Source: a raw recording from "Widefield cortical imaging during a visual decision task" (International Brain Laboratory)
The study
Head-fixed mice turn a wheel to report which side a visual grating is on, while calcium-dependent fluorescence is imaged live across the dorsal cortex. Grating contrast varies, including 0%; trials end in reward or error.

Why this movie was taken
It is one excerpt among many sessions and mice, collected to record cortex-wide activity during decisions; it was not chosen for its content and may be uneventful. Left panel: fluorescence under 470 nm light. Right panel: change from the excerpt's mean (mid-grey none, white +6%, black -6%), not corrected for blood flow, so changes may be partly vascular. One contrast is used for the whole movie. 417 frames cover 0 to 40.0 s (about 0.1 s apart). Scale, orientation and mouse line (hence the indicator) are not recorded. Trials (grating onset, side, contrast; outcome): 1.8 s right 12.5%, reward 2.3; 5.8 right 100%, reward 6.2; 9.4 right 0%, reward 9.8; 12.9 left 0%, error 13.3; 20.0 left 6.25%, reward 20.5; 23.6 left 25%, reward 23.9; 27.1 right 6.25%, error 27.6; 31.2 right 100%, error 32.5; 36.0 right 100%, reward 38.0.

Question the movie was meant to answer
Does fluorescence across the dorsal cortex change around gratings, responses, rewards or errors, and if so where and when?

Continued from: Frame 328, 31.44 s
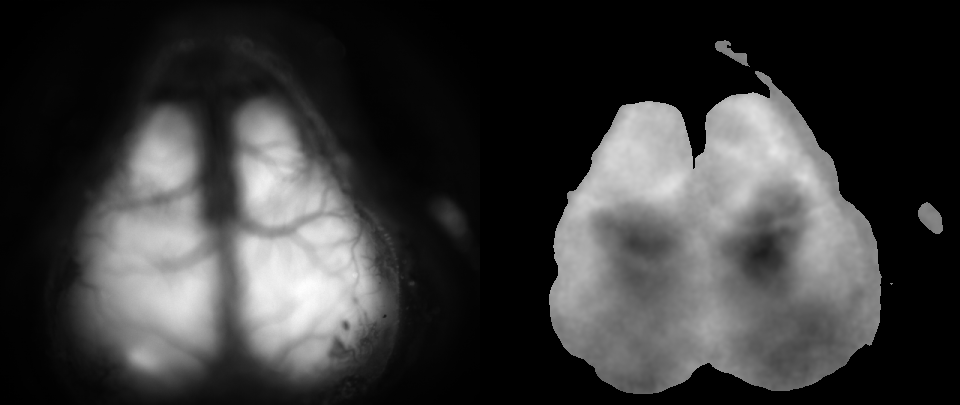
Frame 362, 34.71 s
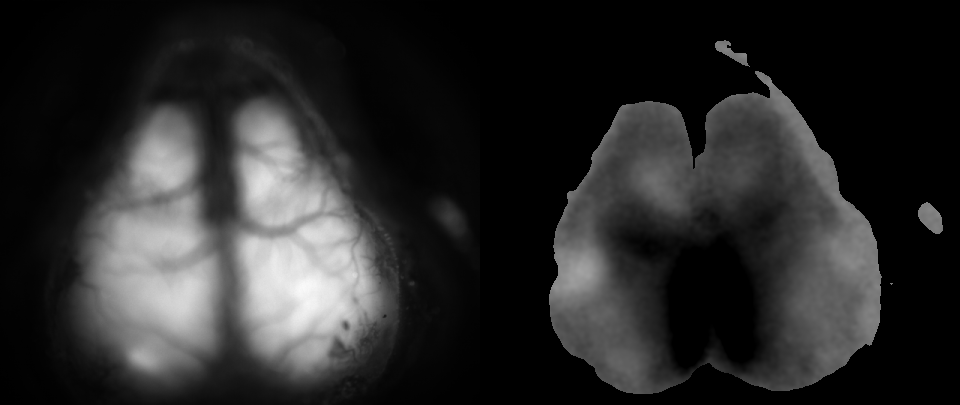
Visual cortex contralateral to the full-contrast grating probably activates strongly while sensorimotor cortex leaves its trough in a broad burst; later, retrosplenial cortex shuts down sharply. Posterolateral cortex keeps its one-sided lead, reaching about 3% against 1.7% by 2.02 s after 30.0 s, that is at 32.02 s, then jumps to about 7% by 32.40 s while the other side stays near 2%. This begins before the 32.5 s error and on the side that led after the 5.8 s grating. The second, larger step may reflect the grating moving with the turning wheel across the visual map, or movement boosting the visual response. By 32.02 s the paired dark areas have filled in, and by 32.50 s both hemispheres are well above their means, so the sensorimotor burst was also under way before error feedback, probably through wheel movement.

Paired sensorimotor foci peak near 32.88 s and remain clear at 33.08 s, perhaps continuing limb or face movement. The veins flare briefly at 33.65 s, probably reflecting venous pressure or brain motion.

Sensorimotor dimming is already present by 34.3 s. Tissue flanking the posterior sinus follows from 34.5 s and falls steeply to about -8% at 34.71 s, while sensorimotor cortex reaches about -4.6%. The midline was not a hotspot of the burst, so falling firing seems likelier than local hyperaemia, though blood may add. Similar dimming followed the 9.8 s reward, so it is not error-specific. Medial frontal cortex is relatively spared, and one lateral patch is active.

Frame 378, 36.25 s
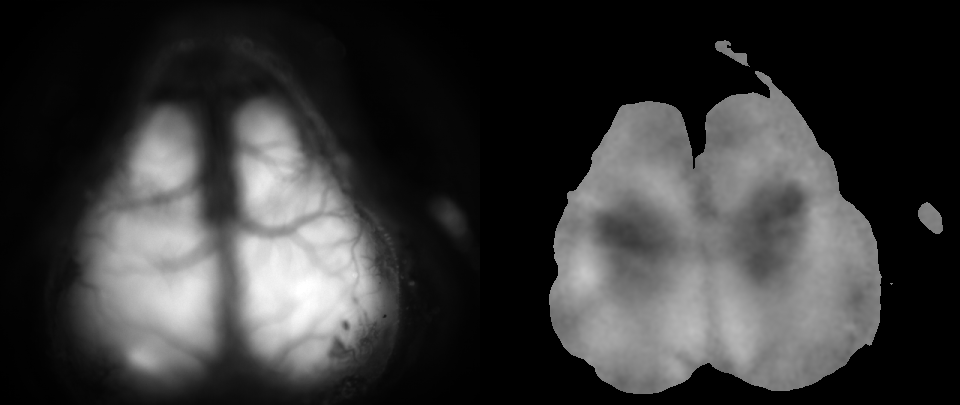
Sensorimotor cortex stays suppressed while retrosplenial cortex dips a second time, then both lift around the 36.0 s grating and visual cortex probably responds on one side. Sensorimotor cortex is deepest, about -5%, at 35.00 s. Posterior midline tissue recovers to about -2.5% by 35.19 s but falls again to about -6% at 35.38 s, and is released within 0.1 s. Because sensorimotor dimming began first and the midline dips again inside it, the suppression is not simply passed from retrosplenial to sensorimotor cortex; a shared lull with brief extra retrosplenial pauses fits better. These dips are too fast for local hyperaemia.

At 35.48 s much of the cortex brightens and veins stand out bright across the dim tissue, so blood or brain motion probably contributes. Sensorimotor dimming survives and becomes more focal by 35.96 s, with the sinus barely outlined, consistent with held stillness. A lateral focus in one hemisphere was already strong by 35.38 s and fades slowly, so the grating did not cause it.

By 36.25 s most cortex rises and the trough becomes shallower, as it did 0.24 s after the previous full-contrast grating. Farther back, posterolateral cortex gains about 2% since onset in the hemisphere that led on both earlier full-contrast trials, against about 0.6% in the other. This small lead fits a contralateral visual response to the right grating; the shared rise remains inseparable from arousal or movement onset.

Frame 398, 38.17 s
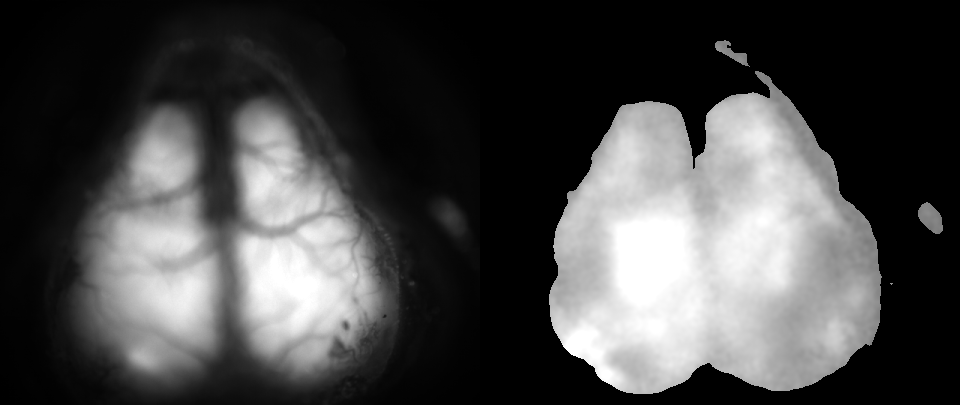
Visual cortex contralateral to the grating probably stays engaged through the long response while sensorimotor cortex ends its trough and is active in two stages before the reward. The one-sided posterolateral lead continues at 36.54 s, about 1.5% against none on the other side, while the paired dark areas have gone. Frontolateral sensorimotor cortex rises modestly in both hemispheres at 36.92 s, probably with an initial limb or face movement, and is fading by 37.21 s. Posterolateral foci then strengthen on both sides, but the leading hemisphere climbs to nearly 7% by 37.50 s against less than 3%, and stays high to 38.17 s. The full-contrast grating normally moves with the wheel, so this second, larger step could come from the grating sweeping across the visual map; movement or arousal may also boost it.

The veins flare at 37.12 and 37.50 s and lose contrast by 37.88 s, before the 38.0 s reward, so reward licking cannot explain these swings; venous pressure or brain motion could. Medial limb or trunk cortex is already saturating in one hemisphere at 37.88 s, so wheel movement probably started it. By 38.17 s that patch has widened and its weaker partner has brightened, perhaps with added reward-related movement or arousal.

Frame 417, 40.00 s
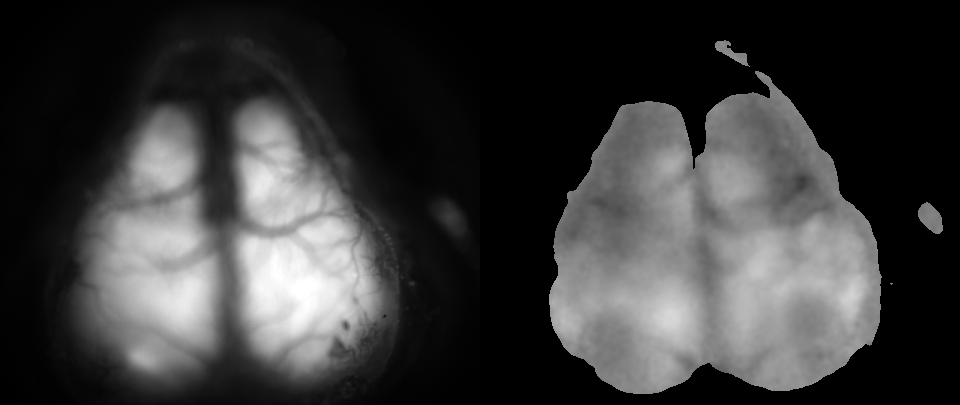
Sensorimotor cortex peaks after the 38.0 s reward, then its activity switches hemispheres before a new trough begins. At 38.46 s medial and frontal cortex saturate together in the largest burst of the excerpt, much as around the 20.5 s reward; the sinus brightens too, so blood or brain motion probably inflates a real, movement-related burst. The one-sided posterolateral activity meanwhile fades from about 7% at 38.17 s to near its mean by 38.94 s, so the probable visual response does not outlast the trial for long. By 38.75 s the strongest focus is anterolateral in the hemisphere that was weaker at 38.17 s. Paired foci survive as surrounding cortex dims at 39.04 s, supporting local firing, perhaps licking or face movement.

That hemisphere saturates again at 39.71 s, slightly farther back and medial, while its partner fades, so a limb movement on one side may follow. By 40.00 s this focus has collapsed and frontolateral cortex dims bilaterally, with medial frontal islands brighter than their surroundings as in earlier troughs; the darker sinus suggests blood contributes.

Across the excerpt, the large sensorimotor swings follow probable movement, stillness and arousal better than contrast or outcome. The clearest grating-related signal is the posterolateral lead in one hemisphere after all three full-contrast right gratings; no consistent reward or error response stands out.

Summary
Neurons firing raise calcium and brighten the indicator, while blood in the same tissue absorbs light, so each patch mixes activity with vascular change. Sensorimotor cortex repeatedly alternated between bilateral troughs and bursts. Troughs bottomed near 0.3, 4.4, 8.4, 11.7, 16.5, 23.6, 26.4, 29.5 and 35.0 s, with another starting at 40.0 s. They probably reflect lower firing during stillness, deepened at times by blood. Bursts near 2.1, 6.2, 9.9, 13.2, 20.5, 21.8, 24.9, 27.6, 32.9 and 38.5 s recruited anterolateral foci and usually paired medial patches, probably face, forelimb, limb or trunk areas engaged by wheel turning, licking or arousal.

Probable retrosplenial cortex dipped briefly and repeatedly within the troughs. Posterior cortex brightened strongly and one-sidedly at 14.42 s. Veins flared for as little as 0.1-0.2 s and stayed bright from about 14 to 19 s; the vessels did not shift sideways, so venous blood or motion along the imaging axis contributes.

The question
Yes in part. Fluorescence changes around every trial, mostly in sensorimotor cortex. Activity rose before onset on six of nine trials, when the standard task requires a still wheel (PMC8137147), occurred without contrast (9.33-9.81 s) and preceded reward or error (5.96, 27.40, 37.88 s). On the 23.6, 31.2 and 36.0 s trials sensorimotor cortex was still dim at onset.

A probable visual response is visible after all three full-contrast right gratings: posterolateral cortex of the same hemisphere, presumably the left, led the other from about 0.16-0.25 s. Its gain by 0.2-0.45 s was 5.2, 3.2 and 2.5%, against 3.7, 0.5 and 0.8% on the other side. Trials at 12.5% or less showed no clear lead. In two other sessions of this mouse, full-contrast right gratings gave the same lead and left gratings of 25% or more the reverse. On the two slow trials a larger step to about 7% followed 1-1.5 s after onset, possibly as the wheel moved the grating.

No consistent reward or error response was separable. The activation at 14.42 s was not repeated after the 27.6 s error, and waits after the last two errors (3.5-3.6 s) barely exceeded those after rewards (3.1-3.5 s). Nine trials without wheel traces or blood correction cannot settle the rest.

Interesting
1. Retrosplenial dips of 5-9%, most lasting a few tenths of a second, recurred within sensorimotor troughs (4.9, 11.5, 12.0, 29.0, 30.6, 34.7, 35.4 s), sometimes beginning with or after the sensorimotor fall. Other sessions of this mouse show similar dips. They could be brief pauses in firing during quiet states, not a lull travelling between areas. Confidence is moderate for the pattern, low for the mechanism. Haemodynamic correction, pupil tracking and electrodes would test it.

2. Medial frontal islands dimmed less than their surroundings in several troughs (0.29, 4.52 s), and one brightened at 30.10 s during the deepest. Secondary motor cortex might hold preparatory or waiting activity, though its swings are smaller throughout. Confidence is moderate for the sparing, low for the function. Atlas registration, face and wheel tracking and local silencing would help.

3. Anterolateral troughs were deeper in one hemisphere, but that hemisphere's bursts were also larger (about -8 to +10%, against -6 to +8%). A larger local signal, from expression, optics or vessels, explains this better than suppression confined to one side; preferred limb use remains possible. Confidence is moderate. Paw tracking and an isosbestic reference channel would separate these.

